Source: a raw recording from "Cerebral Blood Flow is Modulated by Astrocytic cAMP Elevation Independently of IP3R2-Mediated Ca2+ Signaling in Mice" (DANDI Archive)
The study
Astrocytes wrap the brain's blood vessels. The authors ask whether raising astrocyte cAMP changes vessel diameter, and whether that needs calcium release through the IP3 receptor type 2 (IP3R2). bPAC, a bacterial enzyme that makes cAMP under blue light, was expressed in mouse cortical astrocytes by AAV.

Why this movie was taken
It is one of many recordings comparing IP3R2 wild-type and knockout mice, with startle and whisker stimulation as other comparisons. This is an awake wild-type male, 20 weeks, with bPAC. Somatosensory cortex is seen from above with a one-photon macroscope. Left: fluorescence of a red astrocytic calcium indicator (brighter when calcium rises); vessels are dark and single cells are not resolved. Right: smoothed brightness change from the first 14 s (mid-grey none, white brighter, black dimmer; -20% to +20%). Blue light is on from 14.2 to 15.2 s; the even flash then is light leaking into the camera. The clip is an excerpt, 0 to 89.4 s, 150 frames about 0.6 s apart, each averaging 3 raw frames. Bleaching and motion are uncorrected; these and blood volume also change brightness. Scale not recorded; orientation may be rotated or mirrored.

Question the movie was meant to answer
Does the astrocytic calcium signal, or the look of the vessels, change after the light pulse in a wild-type mouse, and if so when, where and in which direction?

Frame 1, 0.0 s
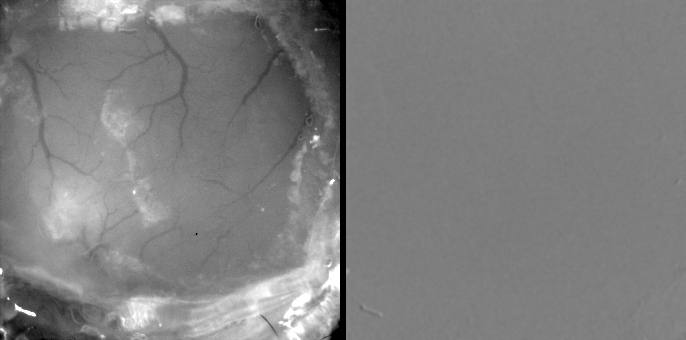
Astrocytes tile the mouse cortex in adjoining territories, linked by gap junctions, and their endfeet ensheathe the penetrating arterioles, capillaries and veins below the branching pial vessels seen here. Those vessels look dark, mainly because haemoglobin absorbs light and plasma carries no indicator, so the glow between them is pooled from many astrocytes, somata and fine processes together. In other work, astrocyte calcium rises largely when Gq-coupled receptors, driven for instance by noradrenaline during arousal, produce IP3 and open IP3R2 on the endoplasmic reticulum. cAMP is a separate messenger, acting through PKA and Epac; it can mobilise glycogen and may influence calcium release and vessel tone. Blue light will make bPAC synthesise cAMP inside astrocytes directly, bypassing their receptors, in a mouse whose IP3R2 is intact.

For now the light is off and the astrocyte population sits at its resting calcium level: the change map is almost flat across the cortex, with no patch or wave departing from baseline. The pial trunks and their branches are sharply outlined, giving a reference for later calibre. The brighter patches over the cortex probably reflect uneven expression or overlying tissue rather than activity, since they do not appear in the change map.

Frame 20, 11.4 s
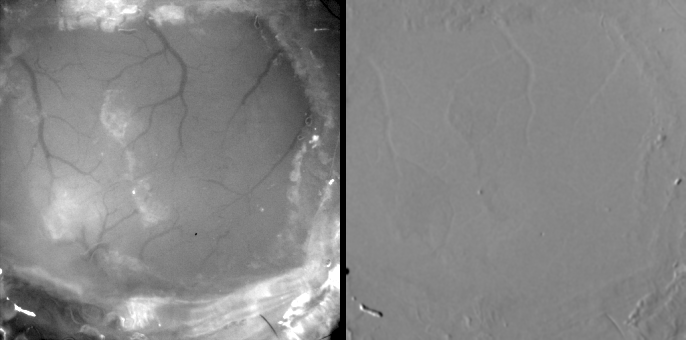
The mouse most likely moved just before the light pulse, after about 10 s in which its astrocytes stayed at rest. Up to 9.6 s the cortical signal stays flat, with no wave or local rise, so this population is quiet without stimulation. At 11.4 s, pial vessels, window margin and small bright specks all gain paired light and dark edges together. Dilation or constriction would alter vessels alone, so the whole preparation has shifted slightly and this says nothing about vessel tone.

The parenchyma is also faintly and evenly brighter. That could be motion, a change in blood volume or the start of a calcium rise; one frame cannot separate them. The movement matters, though: in other awake-mouse studies, locomotion or startle releases noradrenaline, and astrocyte calcium rises through Gq and IP3R2 within seconds. If that is starting here, any rise around the coming pulse could owe something to arousal, since bPAC has not yet been activated.

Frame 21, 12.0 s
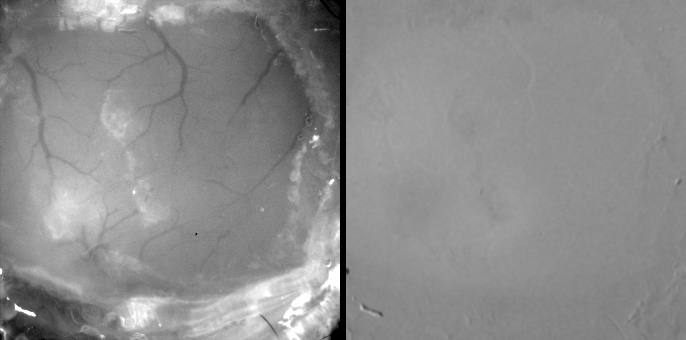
The astrocytes are probably beginning to raise calcium across much of this cortex, about 2 s before blue light can activate bPAC. The tissue has slid back only about half way, so paired edges along the vessels are fainter but not gone, yet the parenchyma has brightened by 2 to 4%, most on the side with the bright patches. A rise that broadens while displacement shrinks is hard to explain by motion alone. Less absorption by blood could also unmask fluorescence: the central and far-side pial trunks stand out several percent less from the tissue, although none visibly narrows.

The bright patches gain less than the tissue around them, which supports the earlier idea that much of their glow comes from overlying or unresponsive material, diluting any calcium change beneath.

Near-synchronous onset without a travelling front would suit a diffuse signal such as noradrenaline after movement, acting through Gq and IP3R2; neither was measured here. If the rise continues, the pulse will reach astrocytes already active.

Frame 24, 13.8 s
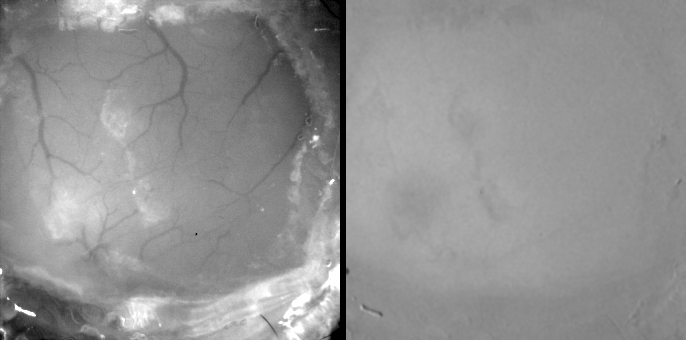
The astrocytes are probably now in a sustained, shared calcium rise, a fraction of a second before blue light can reach bPAC. The parenchyma reaches a plateau by 12.6 s and holds it to 13.8 s, 6 to 7% above rest around the patches and 3 to 4% on the far side, with no moving front.

Two alternatives weaken. Motion alone no longer fits: the preparation stays displaced by about half its 11.4 s shift, but so small an offset shades edges, not open tissue. A brighter lamp would lift everything alike, yet tissue beyond the window margin gains only 1 to 2%; the largest patch gains about 4%, less than its surroundings. Less absorption by blood probably supplies part of the rise, because the central and far-side trunks still look 3 to 7% less dark against the tissue, at unchanged calibre.

A near-simultaneous rise over about 2 s after movement suits arousal-linked noradrenaline acting through IP3R2, still a guess. The pulse will therefore meet an elevated, possibly changing baseline, so any later rise cannot be credited wholly to cAMP.

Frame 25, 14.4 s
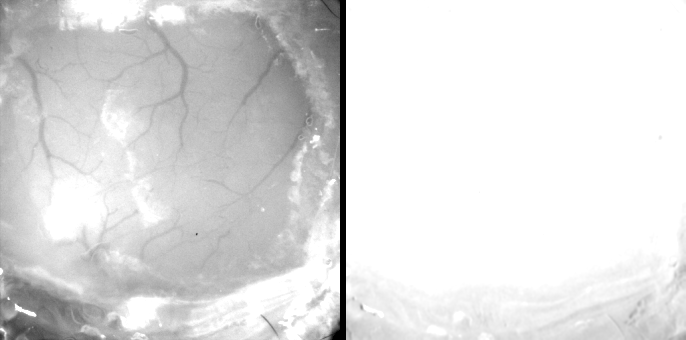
The astrocytes are now receiving the blue light, so bPAC should be starting to convert ATP to cAMP inside them, but this frame cannot show whether calcium responds. The whole field jumps within one frame and the change map saturates over the cortex. Blood-filled vessels, which carry no indicator, brighten too, as does tissue beyond the window margin, so the flash is leaked light rather than a calcium wave.

The mouse probably moves as the light comes on: between 13.8 and 14.4 s the preparation shifts the opposite way from before, past its resting position. The visible flash could have startled it, adding arousal to the stimulus.

The pial trunks keep their approximate calibre; 0.2 s into the pulse, a vessel response would hardly be expected. In neurons, cAMP-gated currents after a brief bPAC flash peaked within about 1 s and took about 10 s to halve [PMC8522238], so cAMP should outlast this 1 s pulse. The fair comparison afterwards is with 13.8 s as well as with rest, and blue light can briefly brighten some red indicators without any calcium change [PMC3586699].

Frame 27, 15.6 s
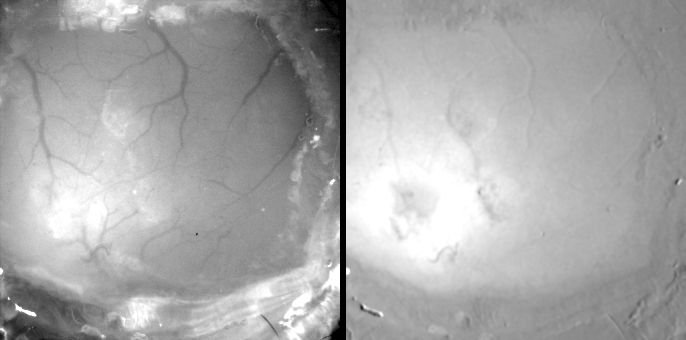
The astrocytes around the largest bright patch now show a strong local signal about 0.4 s after the blue light ended, probably a calcium rise on top of the shared one. The leak has largely cleared, since tissue beyond the margin is back near baseline. A broad zone around the patch is about 20% or more above rest, against 6 to 7% before the pulse, while the wider cortex has roughly doubled its gain to 7 to 9%.

This focal pattern differs from the diffuse pre-pulse rise. It suggests that bPAC, light or indicator is concentrated here, perhaps near the viral injection. cAMP acting through Epac or PKA could favour release through IP3R2, a guess. Blue-driven brightening of the indicator could look the same; it should fade quickly, whereas calcium may grow or spread.

The mouse also moved during the light: the preparation now sits about an eighth of a trunk's width from its 13.8 s position, on the other side of rest, which gives the faint lines along the trunks. Startle raises cortical astrocyte calcium through alpha-1 receptors in other work [PMC6981284], so arousal could add to this response. The patch core gains less, consistent with a bright or unresponsive background.

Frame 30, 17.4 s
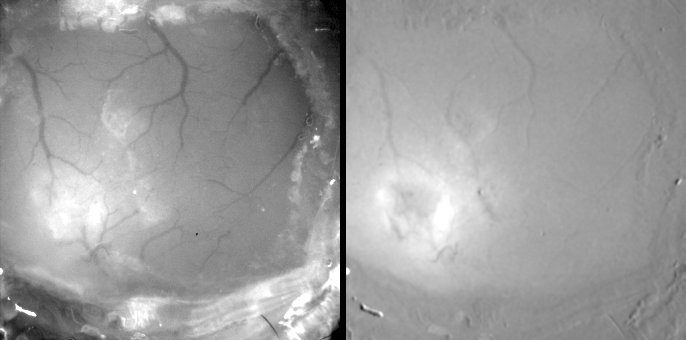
The astrocytes around the large patch reach their strongest signal near 16.2 s, about 1 s after the light ended, then lose much of it by 17.4 s. The zone near or above 20% first widens by about 40%, then contracts to small remnants flanking the core, with no outgoing wave. Growth in darkness favours a calcium rise over blue-driven brightening of the indicator, which in R-GECO1 decays within about 1 s [PMC3586699], but both may contribute at first. Pumping by SERCA and the plasma membrane could clear calcium this fast; if bPAC is still active, as expected, calcium is not simply following cAMP.

The wider cortex dims too, from about 8 to 5%, and the pial trunks darken against it. The preparation has held its new position since 15.6 s, so displacement cannot explain this change, and weaker gain over vessels should fade as the tissue dims. More blood absorbing light fits better. The central trunk may be 3 to 5% wider, near the limit of detection, while the other trunks show no clear change, so slight dilation is possible but not established.

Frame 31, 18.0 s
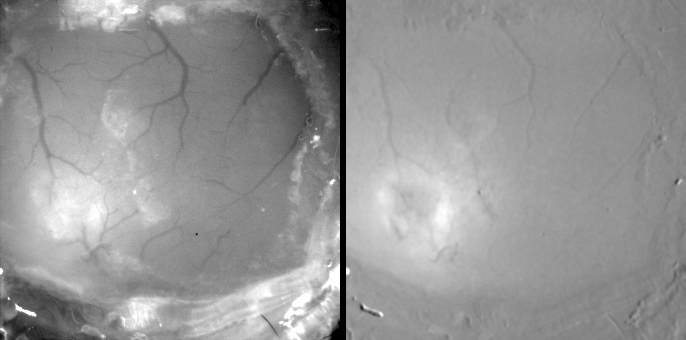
The astrocytes around the large patch are still losing signal about 3 s after the light ended, and the fade happens in place. The last strong remnant beside the core shrinks to a pale spot, and the ring dims to about 14% above rest with no front leaving it. Calcium is therefore probably being pumped back into the ER and out of the cells faster than it is released, with no sign of spread to neighbouring astrocytes. The wider cortex is down to 3 to 4% above rest, which means it has lost the gain added after the pulse and is back near its 13.8 s level, still above true rest.

The pial vessels stay darker than at rest against the tissue, the left trunk most clearly, and fine branches show in the change map. Weaker gain over vessels should fade as the tissue dims, and the residual shift is steady, so neither explains lines that persist. More blood absorbing light, with or without slight dilation, fits better and would deepen the dimming. Whether cAMP or arousal drives it cannot be told here.

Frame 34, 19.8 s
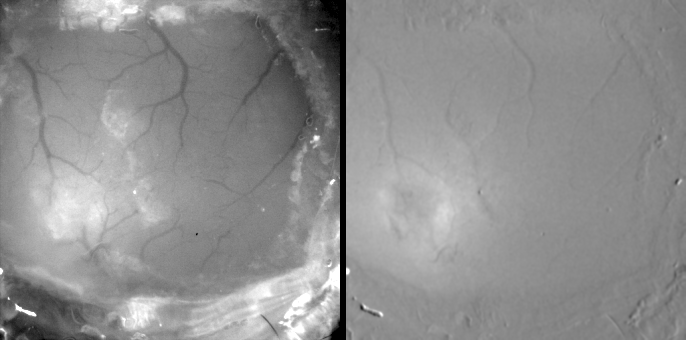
The astrocytes around the large patch continue to recover, most likely because SERCA and plasma-membrane pumps remove calcium faster than any remaining release supplies it. The ring dims steadily and in place, from about 14 to 10% above rest between 18.0 and 19.8 s, leaving pale shoulders either side of the core. No front leaves it, and the wider cortex settles to 2 to 3%. If bPAC is still making cAMP, as its expected lifetime suggests, cAMP alone is not sustaining high calcium here. Slow recovery of a blue-brightened indicator is now less likely: in R-GECO1 that brightening decays within about 1 s [PMC3586699], though the indicator here is not named.

The pial vessels have probably not dilated further. The left and central trunks keep their dark lines, while those on the far side soften. The preparation has not moved since the pulse, so changing displacement is not the cause. Before the pulse a modest tissue gain came with a lighter central trunk; now a smaller gain comes with a darker one, so more blood absorbing light is likely. The central trunk may still be a few percent wider, but that is close to the limit.

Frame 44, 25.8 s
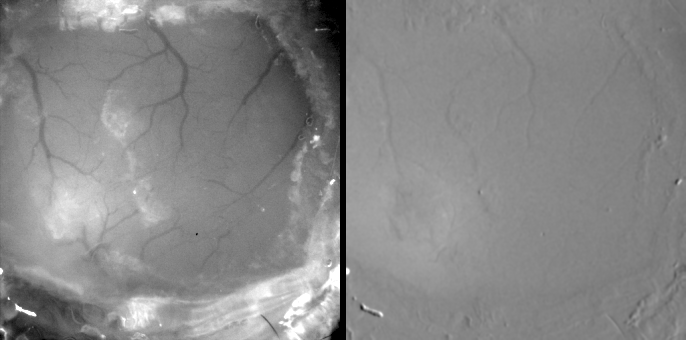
The astrocytes around the large patch have lost most of their rise about 10 s after the light ended, but are not fully at rest. The shoulders flanking the core sink in place from about 10 to 7% by 22.8 s, lift slightly near 24 s together with the wider cortex, then fall to about 5% by 25.8 s; the wider cortex ends 1 to 2% above rest. No large second rise or outgoing wave appears. The local response was therefore one transient with a tail lasting beyond 10 s. If bPAC kept making cAMP for much of this time, calcium fell despite it, perhaps because IP3R2 release had ended or inactivated while pumps kept refilling the ER.

The small lift and final dimming reach the whole cortex, so changing shared calcium or blood absorption could contribute, and bleaching to the dimming.

The left and central trunks stay slightly darker than at rest against the tissue. The residual shift is constant, so it cannot produce darkness that slowly eases; more blood in or over the trunks fits better. The central trunk may be 2 to 4% wider, which is near the limit, and no calibre change is certain.

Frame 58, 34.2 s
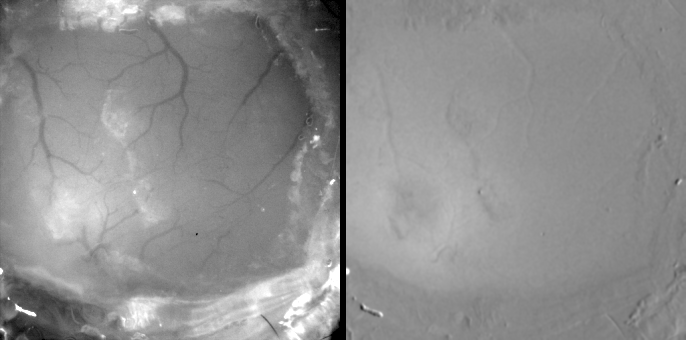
The astrocytes around the large patch may be raising calcium again, about 18 s after the light ended, but blood probably shares in the change. The zone does not simply sink after 25.8 s: it lifts to about 7% above rest near 27.6 s, falls to 3% by 31.2 s, then climbs to 8% at 34.2 s, with weaker parallel swings across neighbouring cortex and no front. The preparation nudges slightly near 33.0 s and tissue beyond the margin on the far side briefly brightens, so the mouse probably moved a little.

No blue light is on, so direct brightening of the indicator cannot explain this rise. Fresh arousal acting through IP3R2, spontaneous activity or a late effect of cAMP could. The same focus recurring without light weakens my 15.6 s inference that it marked concentrated bPAC or light; strong indicator expression or responsive astrocytes may suffice.

The central and far-side trunks become a few percent lighter against the tissue than at rest by 34.2 s, so less absorption by blood could help brighten the cortex. The darkness seen after the pulse has gone from them, and sustained dilation is not supported.

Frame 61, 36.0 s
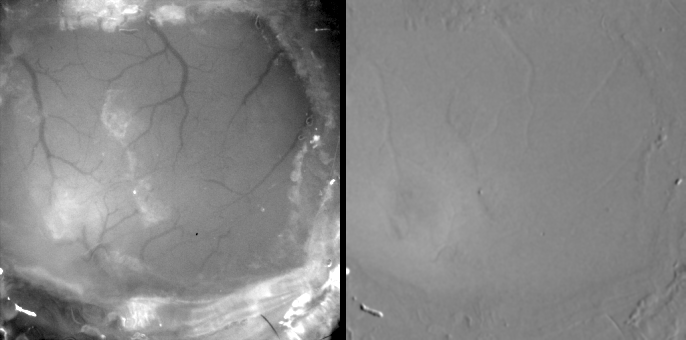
The cortex is already losing its latest brightening, so any calcium rise in the astrocytes around the large patch was small and brief, growing for only about 2 s before it reversed. From 34.2 to 36.0 s the pale zone sinks step by step in place, from about 8 to 5% above rest, and the weaker gain across neighbouring cortex falls with it, leaving a faint ring around the core. Nothing spreads outward, so if calcium rose it was probably pumped away within each territory rather than travelling through gap junctions.

This short event weakens the idea of a sustained late effect of cAMP. A passing arousal signal or spontaneous IP3R2 release fits better, though neither was measured, and a momentary change in blood absorption could contribute.

The pial trunks do not darken as the tissue falls: the left trunk's extra darkness fades to its resting level, while the central and far-side trunks stay slightly lighter than at rest. The preparation is still and calibre does not clearly change, so the extra absorption that followed the pulse has now left the left trunk too, and more blood in the trunks does not explain the fall.

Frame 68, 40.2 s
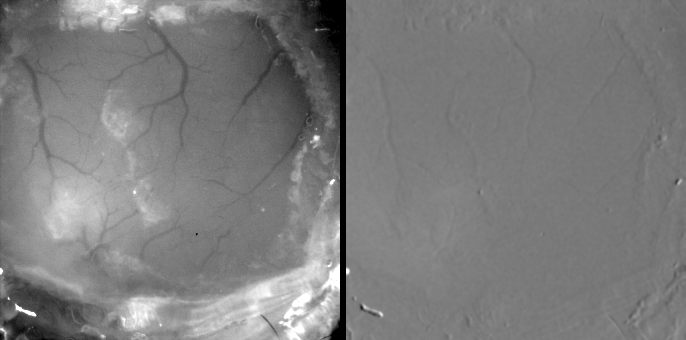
The cortex goes through another small, brief swing, most of it probably a change in blood absorption, and ends at or slightly below rest. The zone around the large patch falls to about 3% above rest by 37.2 s, returns to 4% at 38.4 to 39.0 s with a weaker gain across neighbouring cortex, then drops to below 1% at 40.2 s. The patch core again gains less, and no front spreads outward.

The pial trunks mirror this swing. The central and far-side trunks become about 8 to 11% lighter against the tissue at 39.0 s and return to their resting darkness by 40.2 s, while the preparation stays still and their calibre does not clearly change. Blood that absorbs less light lets more fluorescence out, so trunks and tissue would brighten together. A fall completed within little more than 1 s is also fast for calcium across a whole astrocyte population, although calcium may contribute.

Coming 4 to 5 s after the last peak, this swing suggests one ongoing fluctuation rather than separate astrocyte events, and nothing in it suggests a sustained effect of cAMP.

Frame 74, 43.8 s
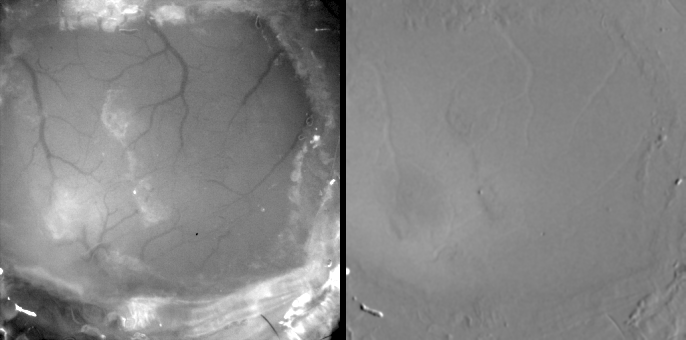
The cortex is brightening again about 28 s after the light ended, and less absorption by blood probably accounts for much of it, with astrocyte calcium a possible partner. The tissue stays near or slightly below rest until 42.6 s, then gains 2 to 3% by 43.8 s, most around the large patch and more weakly on the far side. There is no travelling front, so any calcium part would suit a diffuse drive such as arousal-linked noradrenaline. The preparation shifts very slightly at the same moment, so a small movement of the mouse is likely.

The patch joins in, but gains about 2% where its surroundings gain over 3%, so it stands out as a darker disc. This resembles the rise before the pulse and differs from the much stronger focus after the light. Its cells may respond less or be masked by background.

The central and far-side trunks turn about 10% lighter against the tissue within about 1 s, with little change in calibre. That is too quick and too large for the slight shift, so the blood in them absorbs less light, as after the movement before the pulse. Marked constriction is not supported.

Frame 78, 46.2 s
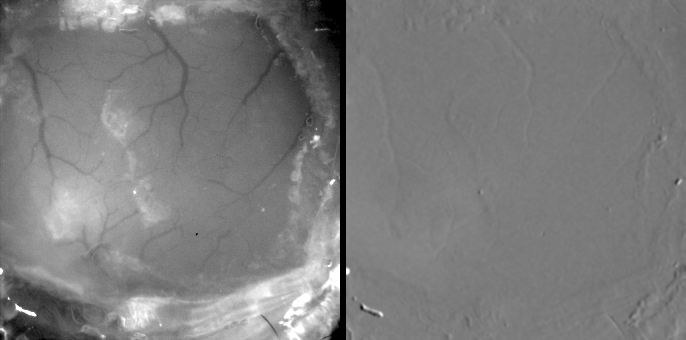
The cortex returns to rest within about 2 s, so the brightening at 43.8 s was another brief swing rather than a sustained astrocyte response. The signal peaks around 44.4 s at about 4% beside the large patch, slips at 45.0 s and falls in place to rest or slightly below by 46.2 s, with no front. The large patch loses its darker outline because the surrounding tissue sinks back further than it does; its core falls too, by about 2%.

A rise and fall of a few percent in roughly 3 s is brief for a whole astrocyte population. Calcium could contribute, but the blood in the pial trunks absorbed least at the same peak, so a passing change in blood absorption fits better, and nothing suggests a sustained cAMP effect.

The trunks recover more slowly than the tissue: at 46.2 s they are still 5 to 8% lighter than at rest, although the preparation has hardly moved. Their calibre stays within a few percent of rest, so pial constriction is unlikely to have driven the swing; a change in blood content or oxygenation is a guess that would not need one.

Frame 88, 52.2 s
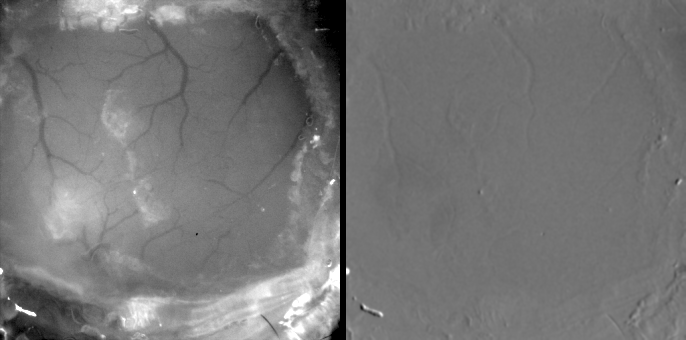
The astrocytes show no late calcium rise about 37 s after the light ended; instead the whole cortex has slipped slightly below its starting signal. The tissue starts near rest and dims slowly in place, reaching a deficit of 2 to 3% by 52.2 s across the patch core, its surroundings and the far side. Faint shoulders beside the core look darkest, because they fall furthest from their 46.2 s level, about 3% against 1 to 2% on the far side. Tissue beyond the margin dims by about 1 to 2% as well.

Unlike the earlier few-second swings, this dip builds over several seconds. Bleaching of the indicator or slightly dimmer light could explain so broad a change, and blood absorbing more light could add to it over cortex. Pumps clearing calcium while little is released through IP3R2 could lower the signal where the transient was largest, but a deficit shared by nearly everything gives that little support, and no late cAMP effect can be claimed.

The pial trunks have returned close to their resting darkness and calibre, which argues against pial dilation as the cause; capillary blood volume cannot be judged here.

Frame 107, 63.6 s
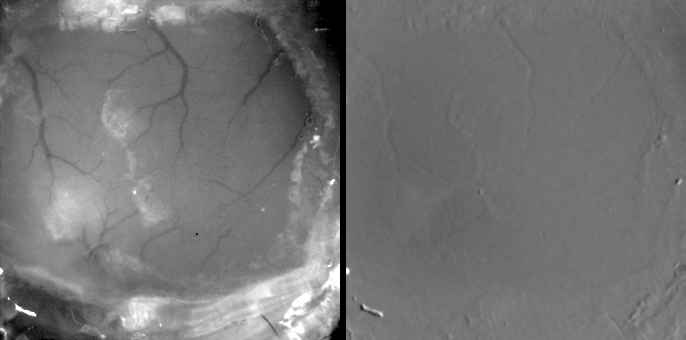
The astrocytes around the large patch stay slightly below their starting signal, about 48 s after the light ended, with no late calcium rise. After a lift of about 1% across the cortex near 54 s, the deficit deepens everywhere. By 61.8 to 63.6 s it is about 4% in the shoulders flanking the core, 3% in the core itself, and 2 to 3% over more distant cortex. Tissue beyond the margin is down by 1 to 2% too, and no front travels.

A deficit lasting over 10 s is unlike the earlier few-second swings. Slow bleaching of the indicator fits well, being largest where indicator-bearing tissue is brightest relative to fixed background. More capillary blood could also contribute. Persistently low calcium would need release to stay below its resting rate, and nothing here tests that.

The pial vessels keep their course and approximate calibre. Their faint light lines persist without any new movement, partly from the old residual shift and partly because blood dims less than the indicator-bearing tissue beside it, so neither late dilation nor constriction is supported.

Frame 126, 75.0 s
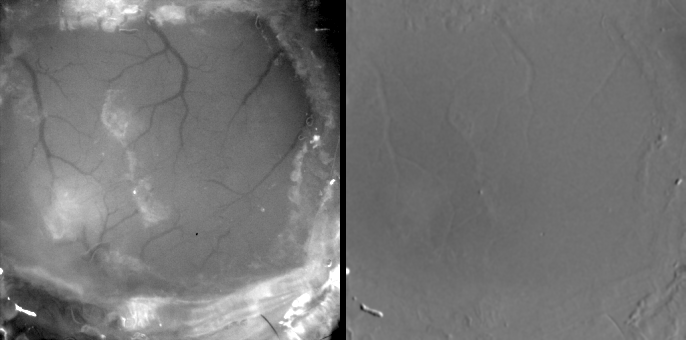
The astrocytes around the large patch stay slightly below their starting signal, now about 60 s after the light ended, and show no late calcium rise. The shoulders flanking the core remain dark through 75.0 s, the core stays nearer baseline, and the dimming of neighbouring cortex toward the smaller patches persists with only slight variation. No front travels.

This plateau complicates the bleaching explanation I favoured at 63.6 s: steady bleaching should keep deepening the deficit, unless a small opposing change hides it. A lasting increase in blood absorption or slightly lower resting calcium also fits, and this signal cannot separate them. A continuing cAMP-driven calcium elevation is not supported.

The pial vessels keep their course and approximate calibre. The light line along the left trunk is a little clearer again, perhaps partly because the vessel dims less than the indicator-bearing tissue beside it; residual displacement also contributes, so it is not evidence of constriction.

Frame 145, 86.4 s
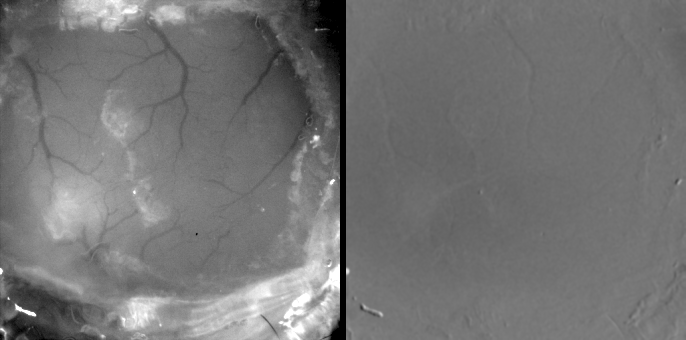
The mouse probably moves again near 82.2 to 82.8 s, and the astrocytes still show no late calcium rise, about 71 s after the light ended. The preparation jumps sideways and settles about half as far from its starting position as before. The shoulders flanking the large patch stay about 4% below their starting signal, ease by only 1 to 1.5% during this episode, and are dark again at 86.4 s. The lift is strongest beyond the far margin, so changing light or blood explains it better than calcium. Bleaching, blood absorption and lower resting calcium remain unseparated as causes of the deficit.

The pial trunks become about 10% lighter against the tissue from 82.8 to 85.2 s and recover by 86.4 s, at near-constant calibre, so less absorption by blood again follows movement. A similar lightening before the pulse came with a tissue gain of 3 to 7%, which supports some real calcium in that earlier rise.

The one clear post-light response therefore remains the transient peaking near 16.2 s. Even if cAMP outlasted it, no sustained calcium elevation followed, and movement before and during the light leaves its cause uncertain.

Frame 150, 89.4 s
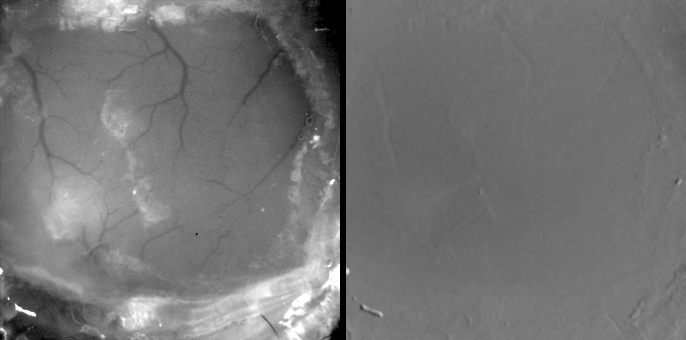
The astrocytes did not visibly change and end the clip about 74 s after the light with no late calcium rise. The shoulders flanking the large patch stay about 4% below their starting signal and other cortex 2 to 4% below, varying little between neighbouring frames, and no front crosses the tissue. If bPAC activity lasts as expected from other work, it should have ended long ago; whether cAMP is also back to rest cannot be seen.

The pial vessels keep their course and approximate calibre. Their faint lines hold while the preparation is still, so they reflect the remaining small shift and slightly dimmer tissue rather than a change in tone.

In this one wild-type recording, then, the tissue signal rose briefly after the pulse, most around the large patch and more weakly across the cortex. The trunks then absorbed slightly more light for some seconds, without clear dilation or constriction. The rise before the pulse, movement during the light, and possible blue-driven brightening of the indicator at first prevent crediting the response to cAMP, and IP3R2's role needs the knockout comparison.

